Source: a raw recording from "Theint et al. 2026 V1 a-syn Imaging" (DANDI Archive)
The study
Lewy body dementias involve alpha-synuclein aggregates in cortical neurons and impaired visual perception. The authors inject primary visual cortex (V1) of Thy1-jRGECO1a mice with alpha-synuclein pre-formed fibrils, which seed aggregates, or a control solution, and image the awake mice through a cranial window over the following months.

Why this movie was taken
It is one of many recordings of spontaneous or visually evoked activity, not chosen for what it shows. Head-fixed mouse 641, upper layers of V1, 5 months after injection; fibrils or control is not stated. jRGECO1a brightens in neurons and their processes when they fire; it does not report aggregates. Left: fluorescence. Right: dF/F in the same field against each pixel's 30th percentile, black 0%, white +60%; faint flickering grain is photon noise. Gratings in one of 8 directions were shown to the opposite eye for 1 s, with 3 s gray between; onsets and directions are not in the file. Clip 0-59.6 s, 150 frames, each averaging 4 raw frames (10 Hz), so 0.4 s apart; 1.1 µm pixels. Frames were rigidly aligned and smoothed; motion in depth and bleaching are uncorrected.

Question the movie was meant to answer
Is there neuronal activity in this field while gratings are shown, and if so where, when and how strong?

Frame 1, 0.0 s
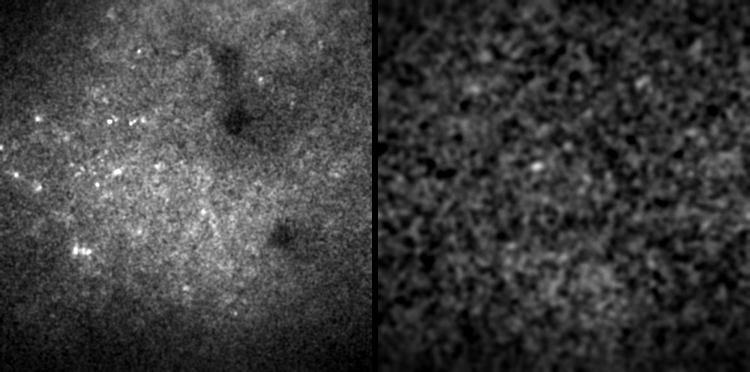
The excitatory neurons of upper V1 show almost no compact firing as the clip opens, although the neuropil already sits somewhat above its clip baseline. In Thy1-jRGECO1a lines the indicator sits mainly in pyramidal cells [PMC6181368], so the diffuse glow is probably neuropil, the dense felt of their dendrites and axons, with few cell bodies standing out. The dark gaps are probably blood vessels or their shadows, which contain no indicator. The small, very bright puncta barely register in dF/F, so they report stored fluorescence rather than firing; jRGECO1a puncta co-localise with a lysosomal marker [PMC4846379], and lipofuscin is another candidate.

When a neuron spikes, calcium enters through voltage-gated channels and binds jRGECO1a, which brightens within tens of milliseconds; in these mouse lines it then halves in about 110-180 ms [PMC6181368]. In healthy V1, a grating drives neurons tuned to its direction, so each stimulus should recruit a partly different set, on top of spontaneous and arousal-linked activity. The experiment asks whether such signalling persists months after injection, when seeded aggregates could have altered the circuit.

At this moment one compact spot near the field's centre is clearly above baseline, perhaps a process or small part of a cell. A broader elevation in the neuropil below it may be weak shared activity, but one frame cannot separate it from noise or tissue movement.

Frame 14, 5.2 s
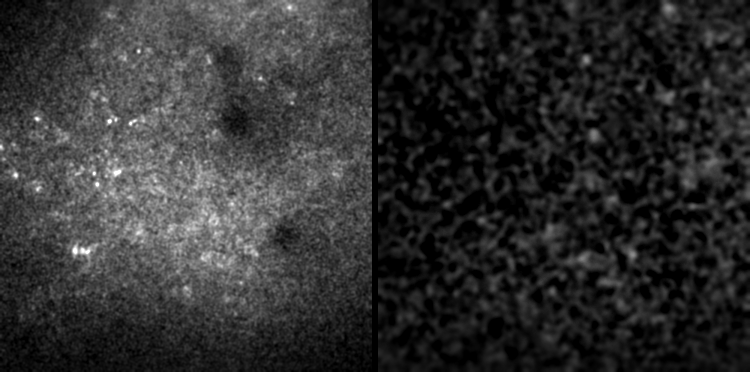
V1 is active in a sparse way, with single small structures and one loose cluster of them firing briefly. The central spot seen at 0.0 s peaks at 0.4 s and flickers again at 2.0 s. A compact source beside the lower vessel-like gap then rises from 0.8 s, peaks at 1.6 s at about 80% above its own baseline, and is near baseline by 2.4 s. That rise and decay fit a short burst of spikes loading jRGECO1a with calcium, probably in a small cell body or a dendrite crossing the plane. Two sites at the upper edge and another in the upper field rise with it at 1.2-1.6 s. Fainter signal beside the lower gap at 3.6 and 5.2 s may be weaker repeats.

A second strong source fires on its own in the lower field, rising at 2.8 s, peaking at 3.2 s and fading by 3.6 s. The nearly one-second lead of the first cluster makes this a separate event rather than the same volley.

The neuropil stays raised through 4.8 s, with a modest peak at 3.6 s, then falls at 5.2 s as the upper-edge site begins to rise again. Shared input or arousal could produce the slow component. A grating should have fallen within this interval, but its onset is unknown and one repeat cannot identify a response.

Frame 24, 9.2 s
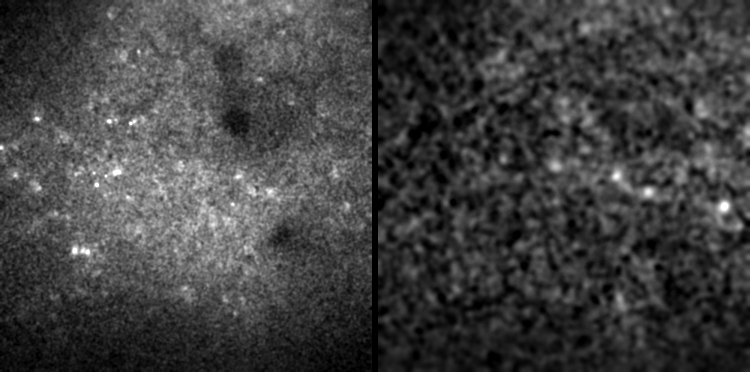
V1 fires in two short volleys separated by a field-wide quiet. At 5.6-6.0 s a round source in the lower field, well away from the lower vessel-like gap, brightens strongly and is gone by 6.4 s, as a brief burst would predict. The upper-edge site that fired at 1.6 s is active with it at 5.6 s, 4 s after its first event. Single sources then take turns at 7.2-8.0 s, including one near the field's side edge and one in the lower centre. After a nearly silent field at 8.4-8.8 s, three sources stand out at 9.2 s, roughly in a row between the two gaps and out to the field's edge, and they also appear in the fluorescence itself. The inner two are faintly bridged, so they may be parts of one dendrite filling with calcium; the outermost is probably a separate cell or process.

The neuropil rises weakly at 7.2-8.0 s, drops at 8.4-8.8 s, and rises by about 14% within 0.4 s at 9.2 s, fitting shared input from a grating or arousal. The stored-fluorescence puncta keep their contrast through both the drop and the rise, so a large depth shift or a change in excitation is unlikely to be the main cause.

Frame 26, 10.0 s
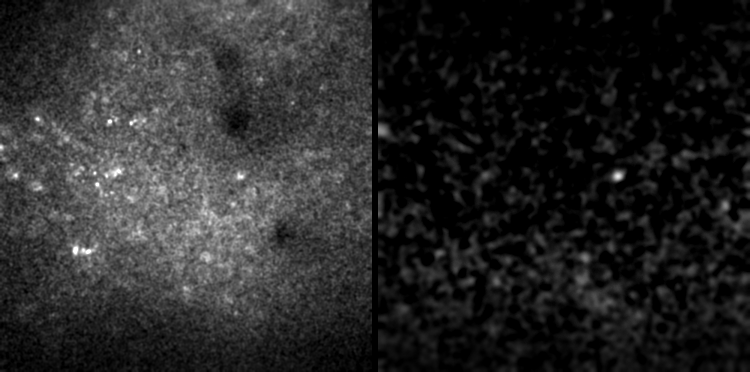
The small active group breaks up over 0.8 s rather than ending together. The innermost source, between the two vessel-like gaps, strengthens at 9.6 s and is still strong at 10.0 s, also in the fluorescence itself, so its cell or dendrite probably fired repeatedly. The outermost source fades steadily, as expected when spiking stops and calcium is cleared. The middle source is lost by 9.6 s, while a nearer spot, where the faint bridge ended, brightens; this could be another stretch of the same dendrite or a neighbouring process. Another source near the field's edge flares only at 9.6 s.

The neuropil falls by about 11% from 9.2 to 10.0 s, most in the upper part of the field and hardly at all in the lower part. The stored-fluorescence puncta keep their contrast, so this looks more like a real loss of shared signal in dendrites and axons than a shift of the plane, although a small movement cannot be excluded. The innermost source therefore keeps firing while the neuropil around it quiets. No grating onset is known, so neither change can yet be tied to the stimulus.

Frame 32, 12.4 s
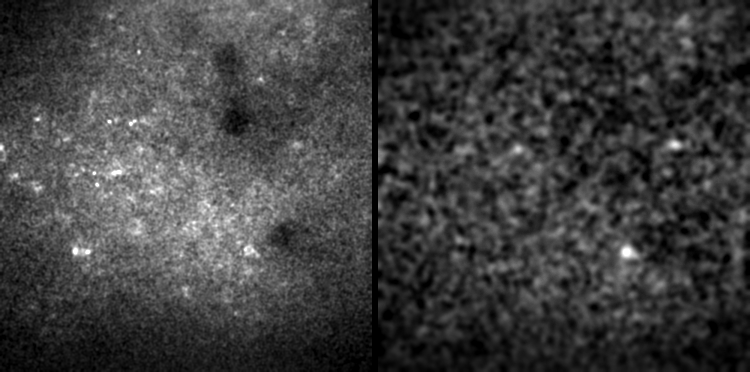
V1 returns to sparse, staggered firing: different small structures take turns instead of the earlier group reigniting. The source between the two vessel-like gaps fades by 10.4 s and is lost by 10.8 s, as expected once spiking stops and calcium is cleared. A separate source near the upper edge peaks strongly at 11.2 s, leaves a weaker remnant at 11.6 s and is gone by 12.0 s, fitting a brief burst in a small cell or process. Another, on the far side of the upper gap, appears at 12.0 s and persists at 12.4 s, when a strong source flares beside the lower gap, also in the fluorescence itself. It is centred about 8 µm from the source that fired there at 1.6 s, so it is probably a neighbouring cell or process, or another part of the same cell.

The neuropil recovers by 10.4 s, dips in the lower half at 10.8 s and rises broadly at 12.4 s, 3.2 s after its 9.2 s rise. The stored-fluorescence puncta do not follow these swings, which favours changing shared input or arousal over movement. The grating timing is still unknown.

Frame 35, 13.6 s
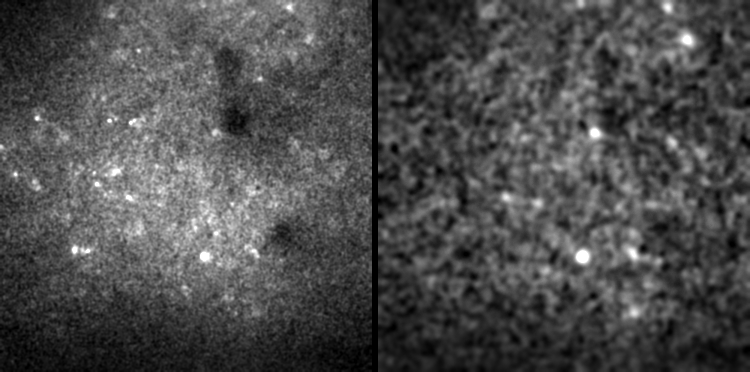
V1 moves from single firings to the largest group so far, spread across the field. By 12.8 s the source of 12.4 s has nearly vanished, while a compact spot left of centre between the gaps flares in that sample alone, fitting one brief burst. At 13.2 s several separate structures rise: one beside the upper gap, one at the upper edge, the source beside the lower gap that fired at 1.6 s, and a strong round one farther from that gap, also clear in the fluorescence. The round source is about 12 µm across, the size of a small cell body, and stays strong at 13.6 s, so it probably kept spiking. The lower-gap source is then fading, and another near the upper edge joins.

The neuropil reaches its highest level so far, about 15% above its clip average at 13.2-13.6 s, as shared input would predict. The stored-fluorescence puncta do not brighten with it, so excitation or focus is not the cause.

The upper-edge site has now fired at 1.6, 5.6 and 13.2 s, with a faint rise near 9.6 s, and the round source at 5.6 and 13.2 s. These repeats fall on the 4 s grating cycle and make visual drive probable, while the different strengths suggest that direction or brain state changes from trial to trial.

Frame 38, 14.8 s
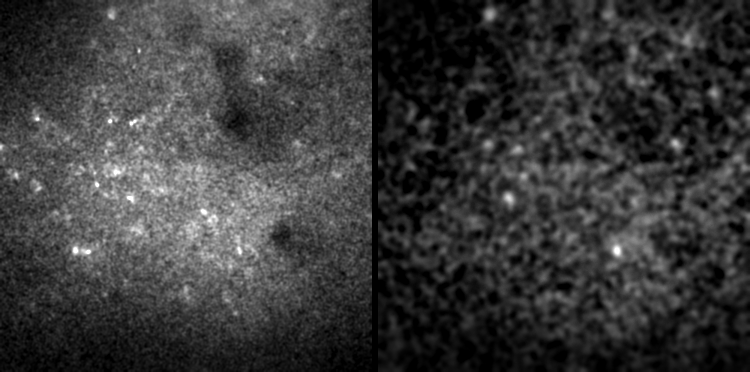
V1's widespread active group breaks up within about 0.8 s, its members ending at different times. The round source shrinks by 14.0 s and is lost by 14.4 s, as expected when spiking stops and calcium is cleared. The source beside the upper gap and the lower-gap source also fade, while the one near the upper edge peaks at 14.0 s before collapsing. On the far side of the upper gap, the structure that came on at 12.0 s is strong again at 14.0-14.8 s after a dip at 13.2-13.6 s, so its cell or process fires mostly before and after the rest of the group. Several small central sites rise at 14.0-14.4 s, and at 14.8 s a compact source flares between the former round and lower-gap sources, probably a neighbouring process.

The neuropil falls slowly, from about 15% to 7% above average, with most loss in the upper field, while the stored-fluorescence puncta keep their contrast. Waning shared input explains this without movement. The replacement of one set of active structures by another about a second later suggests that some neurons respond at a different point in the grating cycle, although spontaneous firing remains possible.

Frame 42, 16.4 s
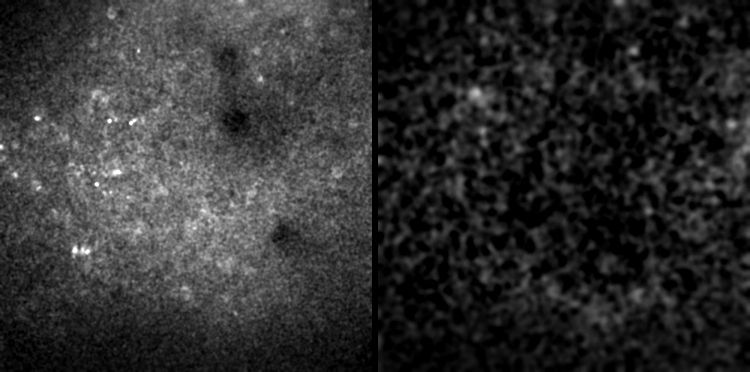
V1's neuropil rises briefly at 15.2 s and then falls back by about 8%, below baseline across the centre by 16.4 s, while isolated sources switch on and off. The compact source that appeared at 14.8 s stays strong through 15.2 s, is weak at 15.6 s and is lost by 16.0 s, as calcium clearance after a short burst would predict. The structure on the far side of the upper gap also stops after 15.2 s. Two sources near the upper edge and upper gap appear at 15.6 s, and another close to the lower gap peaks at 16.0 s; these are probably separate processes firing briefly.

A ring-like structure in the upper field brightens gradually from about 14.8 s and stands out by 16.4 s, in the fluorescence as well as in dF/F. It could be a cell body with an indicator-poor nucleus loading slowly with calcium.

The stored-fluorescence puncta as a whole keep their contrast as the neuropil falls, and individual ones vary only about as much as they do at other times. A tilted depth shift is therefore not needed to explain the fall. No coordinated group forms between the large one at 13.2 s and the end of this interval, which fits the pause between gratings.

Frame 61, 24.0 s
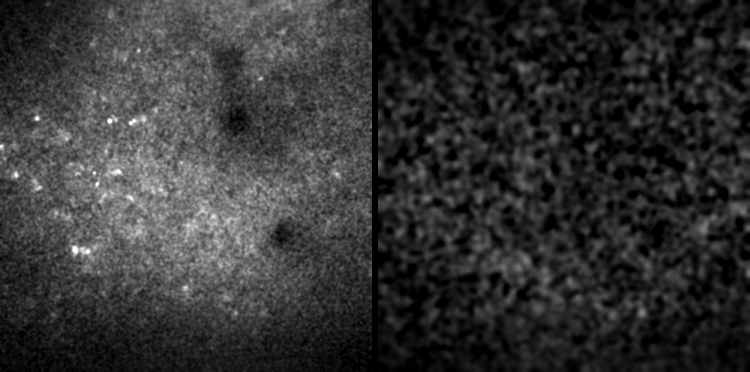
V1's neurons fire as small, changing groups, and part of one group recurs 4 s later. From 17.2 s a source in the upper field rises with the upper-edge site that has fired in earlier cycles; by 17.6 s sources in the centre and at the top join. A different set follows at 18.8-19.2 s, in the centre and between the gaps, and is gone by 19.6 s. At 21.6 s the central and upper-edge sites brighten again, alongside new sources and broadly raised neuropil, and by 22.0 s most of them have faded.

The 17.2-17.6 s group comes 4 s after the 13.2 s one, and the 21.6 s group 4 s after that, so the link to the grating cycle is now strong. The partly different membership fits neurons tuned to different directions, as each grating probably differed.

The neuropil behaves in a repeating way too. It falls well below average at 18.0-18.4 s and again at 22.4-22.8 s, just after each group, and recovers by 20.8 s and 23.6-24.0 s. The stored-fluorescence puncta stay constant through the 22.8 s low, so this is probably quieting of dendrites and axons rather than a depth shift. A shorter dip at 19.6 s falls outside the pattern. By 24.0 s the neuropil has recovered, without compact sources.

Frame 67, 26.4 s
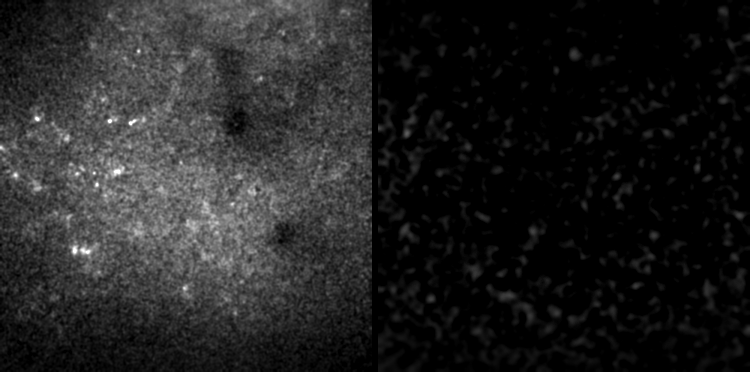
V1 neurons again fire as a small group, about 4 s after the last one, as the grating cycle predicts. The field is nearly without sources at 24.4-24.8 s. At 25.2 s compact structures rise between the two gaps, at the upper edge and at the round site that fired at 5.6 and 13.2 s. The round source strengthens through 25.6 and 26.0 s, as repeated spiking would produce, while the one between the gaps, also active at 9.2-10.0 s, peaks at 26.0 s. A source beside the upper gap that belonged to the 13.2 s group is weakly active too. By 26.0 s the upper-edge source has gone and two others have joined, one near the lower gap and one farther out.

The upper-edge site has now risen in each of seven successive 4 s cycles, so visual drive is very likely. The neuropil is low throughout and rises only slightly at 26.0 s, so the sources are not part of a field-wide brightening.

At 26.4 s the compact sources are mostly lost and the neuropil is lower still. Those at the round site and between the gaps keep a weak local remnant, about a third of their peak, before fading by 26.8 s. In these lines jRGECO1a halves in 110-180 ms [PMC6181368], so such a collapse within 0.4 s needs no depth shift, and the puncta show none.

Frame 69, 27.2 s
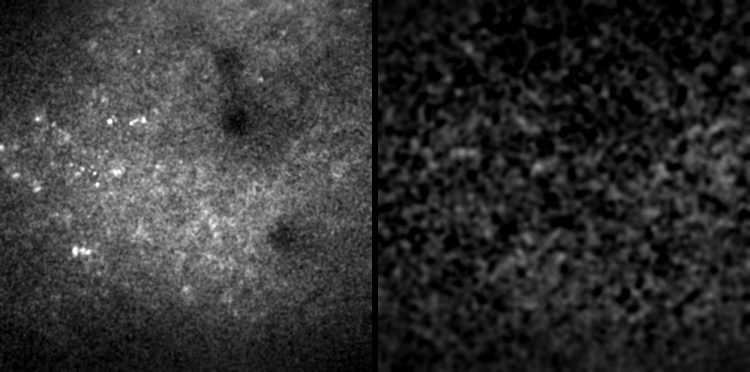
V1 neuropil recovers while the neurons that fired at 25.2-26.0 s stay silent. At 26.8 s nearly the whole field is still below baseline with no clear source, and the last local remnants of the group have faded. By 27.2 s a diffuse, modest rise of about 10% spreads through the middle and lower field and toward the side beyond the lower gap, while the upper centre lags. This resembles the recovery at 23.6-24.0 s, almost one grating period earlier, and probably reflects renewed shared input to dendrites and axons.

The stored-fluorescence puncta do not brighten as the neuropil recovers, so tissue drifting back into focus is a poor explanation.

None of the compact sources reappears. Calcium clearance alone explains their loss, since more than 1 s has passed since their peak. The neuropil therefore rises in a part of the cycle when these particular neurons are silent, which suggests that the two signals follow different inputs, or the same grating at different delays.

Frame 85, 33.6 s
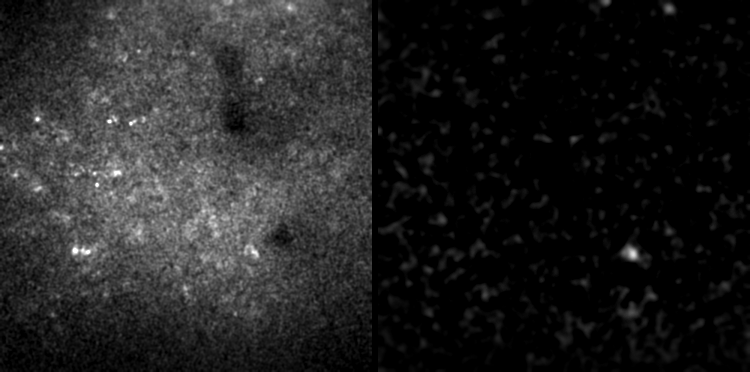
V1 keeps the 4 s rhythm but with two sets of structures firing about half a cycle apart. The set led by the upper-edge site responds only weakly at 29.2-29.6 s: that site, the one between the gaps and one near the side edge rise slightly while the neuropil falls. The same phase returns at 33.2 s with a strong upper-edge response and a strong source beside the lower gap, the one that also fired at 1.6 and 13.2 s.

Between these moments another set is active. Two sources near the upper edge are weakly to strongly raised around 28.4-28.8 s and again from 30.8 to 32.0 s. A central site, one in the lower field and a row running toward the lower gap join at 31.6-32.4 s, with raised neuropil. Sources and neuropil thus rise together in this half of the cycle. The weak 29.6 s response may mean a poorly preferred direction or a change in brain state.

At 33.6 s the neuropil drops by about 6% below average, yet the lower-gap source still shines, having peaked at 33.2 s. The stored-fluorescence puncta do not dim in step, so this is probably a firing cell or process amid quieter neuropil.

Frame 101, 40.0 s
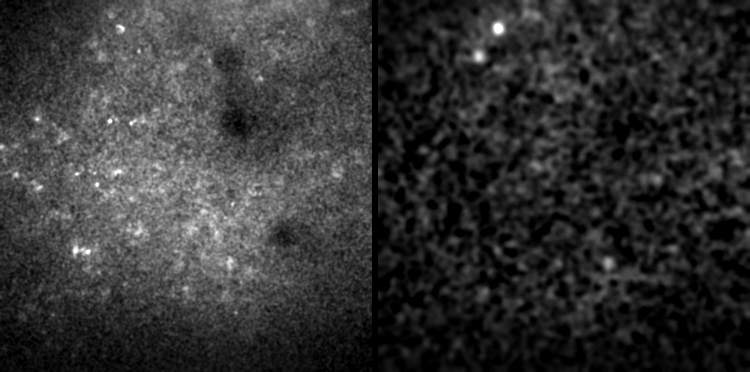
V1 continues to alternate between two sets of active structures on the grating's timescale. The lower-gap source fades through 34.0 s and is gone by 34.4 s. The set of structures active at 31.6-32.4 s partly returns: a central site is raised at 34.8 and again at 38.8 s, and one of the sources near the upper edge fires at 35.2 s and, strongly, at 40.0 s. A site near the lower gap is raised at 34.8 and 38.4-38.8 s as well. Repeats one grating period apart fit visual drive.

The upper-edge site that leads the other set fires strongly from 36.8 to 37.6 s, 4 s after its 33.2 s response, while the neuropil falls. At 38.0 s, with nearly all the neuropil below baseline, a ring-like structure near the lower centre is modestly raised. It could be a cell body with an indicator-poor nucleus that is firing.

By 40.0 s two strong sources near the upper edge and a weaker one below the lower gap appear amid raised neuropil. The brightest is crescent-shaped in fluorescence, so it is probably a small cell body or process that fired. The stored-fluorescence puncta do not rise with the neuropil, which favours calcium entry over refocusing.

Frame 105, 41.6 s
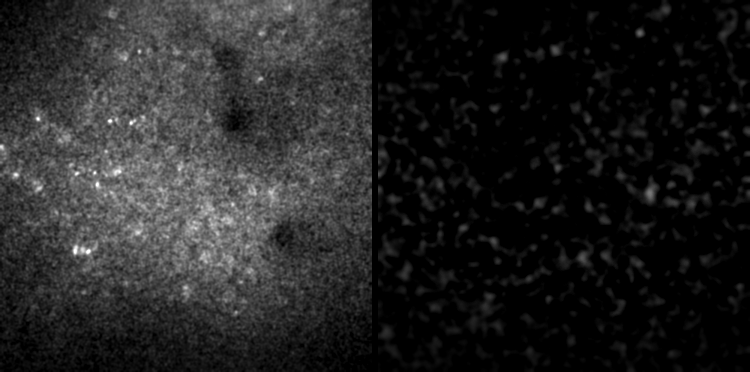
V1's active group breaks up in a staggered sequence while the neuropil falls by about 9% over 1.6 s. By 40.4 s one upper-edge source and the lower one have largely gone, but the crescent-shaped source persists, slightly weaker, and is lost by 40.8 s, as expected when calcium is cleared after a burst.

Meanwhile a compact central source, also visible in fluorescence, flares at 40.4 s with weaker sites around the field. It dims at 40.8 s as a neighbour about 25 µm away rises, perhaps a second process or another stretch of the same dendrite; neither is clear by 41.2 s. Another small structure near the upper edge, beyond the upper gap, then brightens and leaves a weak remnant at 41.6 s, when a faint site also appears between the gaps.

By then most neuropil is below baseline. Its low point comes about one grating period after the low at 37.6-38.4 s, and the stored-fluorescence puncta do not change with it. The fall is therefore better explained by waning shared input tied to the grating cycle than by drift in depth. Sites that fire singly here could still be spontaneous.

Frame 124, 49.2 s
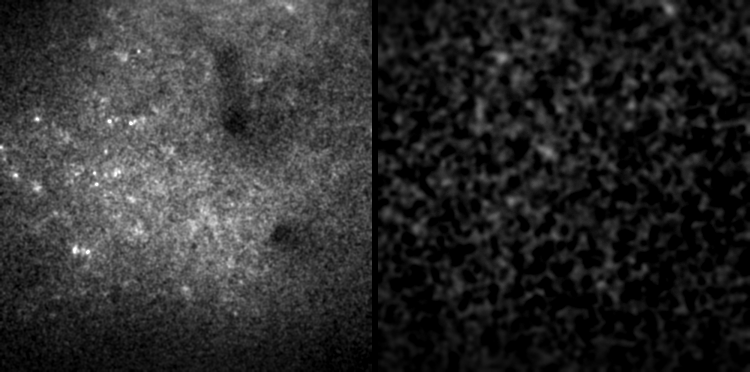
V1 neurons keep firing sparsely, and the grating-paced sites stay among them. The upper-edge site rises at 42.0, 45.6 and 49.2 s, close to 4 s apart. At 42.4 s the round source and the crescent-shaped upper-edge source fire together. At 42.8 s a strong source near the lower gap, also clear in fluorescence, fits calcium entry into a cell body or process and fades by 43.6-44.0 s; a simultaneous rise next to a group of stored-fluorescence puncta is less secure. At 44.0 s another site is raised lower among the puncta.

At 45.2 s the neuropil rises broadly, with the source beside the upper gap strong and the upper-edge and round sites weaker, the combination seen at 13.2 s. Within 0.4 s the neuropil falls by about 11%, while the upper-edge site remains raised at 45.6 s. Such a fall has followed earlier groups at the same point of the cycle, so it supports visual drive rather than opposing it; the puncta keep their contrast through it.

At 48.0 s a strong source with a weaker neighbour appears near the side edge, and it is gone by 49.2 s. The neuropil, low from 45.6 to 48.4 s apart from a small rise at 46.8 s, is moderately raised again at 48.8-49.2 s.

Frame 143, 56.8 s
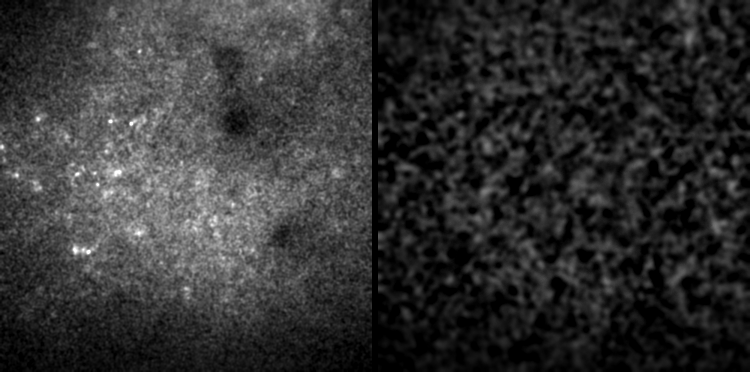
V1 repeats its alternation of quiet neuropil with local firing and broad recovery. At 49.6 s a source in the upper field that also fired at 17.2 s stands out, with the upper-edge site weaker, while the neuropil falls to about 11% below average by 50.4 s. The upper-edge source of 40.0 s fires again at 51.2-51.6 s, when a strong compact source appears beside the row of puncta, also clear in fluorescence. It has a faint tail, so it is probably a small cell body or swelling on a dendrite loaded with calcium by a burst. At 52.0 s it is still strong and another source lower among the puncta joins; both have faded by 52.4-52.8 s.

The field is weak at 52.8-53.6 s, then the neuropil rises by about 10% in a single sample at 54.0 s, with sources beside and beyond the upper gap, and falls back by 54.4 s. At 55.6 s the neuropil rises broadly again, with sources at the upper edge and near the lower gap; by 56.8 s it remains raised but those sources have faded, as shared input outlasting local bursts would predict.

The 49.6 and 54.0 s events and the 51.6 and 55.6 s events form two pairs, each about one grating period apart and about 2 s from each other, matching the two sets of responses seen before.

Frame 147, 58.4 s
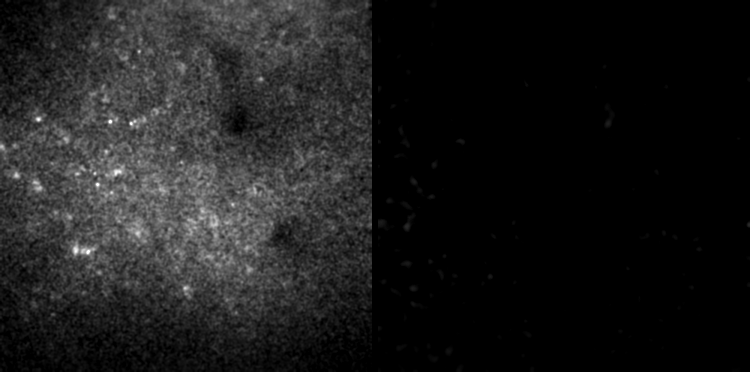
V1's broad neuropil signal drains away while structures paced by the gratings fire locally, and then almost everything drops to the lowest level of the clip. The neuropil decline begins by 57.2 s, when the upper-edge site fires once more, and is most advanced in the lower field. A compact source beside the upper gap becomes strong at 57.6 s and stays so at 58.0 s, also visible in fluorescence, so its small cell body or process probably kept spiking. This is the source that fired at 13.2, 25.6 and 45.2 s. Weaker signal at the round site and near the lower gap accompanies it.

By 58.4 s all of these are lost within 0.4 s, and the neuropil is about 15% below its clip average. In these lines jRGECO1a halves in 110-180 ms [PMC6181368], so sources that stop spiking should leave little after 0.4 s, which is what happens. The stored-fluorescence puncta lose at most about 6% of their contrast, so dimmer excitation does not explain the drop, although a small depth shift may add to it.

The local firing and the fall of the neuropil occupy the same part of the 4 s cycle as earlier ones, while the 55.6 s sources belong to the other half of it. Grating drive is therefore likely for both.

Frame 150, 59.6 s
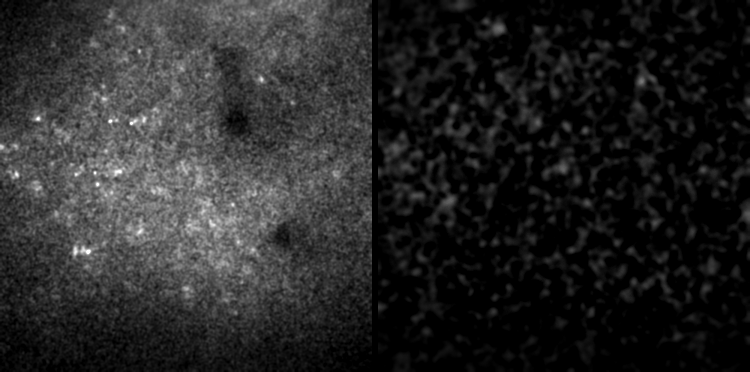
V1's neuropil recovers over about 0.8 s while no strong compact source fires. The signal returns first in weak patches, mainly in the lower and side parts of the field, at 58.8 s, spreads almost everywhere by 59.2 s and is slightly weaker at 59.6 s. This repeats the recoveries near 23.6 and 27.2 s and probably reflects renewed shared input to dendrites and axons; the stored-fluorescence puncta change little, so refocusing is a weaker explanation.

A faint spot beside the upper gap at 59.6 s coincides with a stored-fluorescence punctum, so it is not secure evidence of firing.

Overall, this field shows sparse, brief local activity in small cell bodies or processes, over weak neuropil fluctuations. Both carry a rhythm close to 4 s, the spacing of the gratings: the upper-edge site rose in every cycle, sometimes weakly, and other sites in some of them, as neurons of differing direction preference might. One set fires as the neuropil falls and another about half a cycle away, when the neuropil is high. Stimulus records are needed to say which set follows grating onset and which directions drive it; effects of fibrils cannot be inferred here.

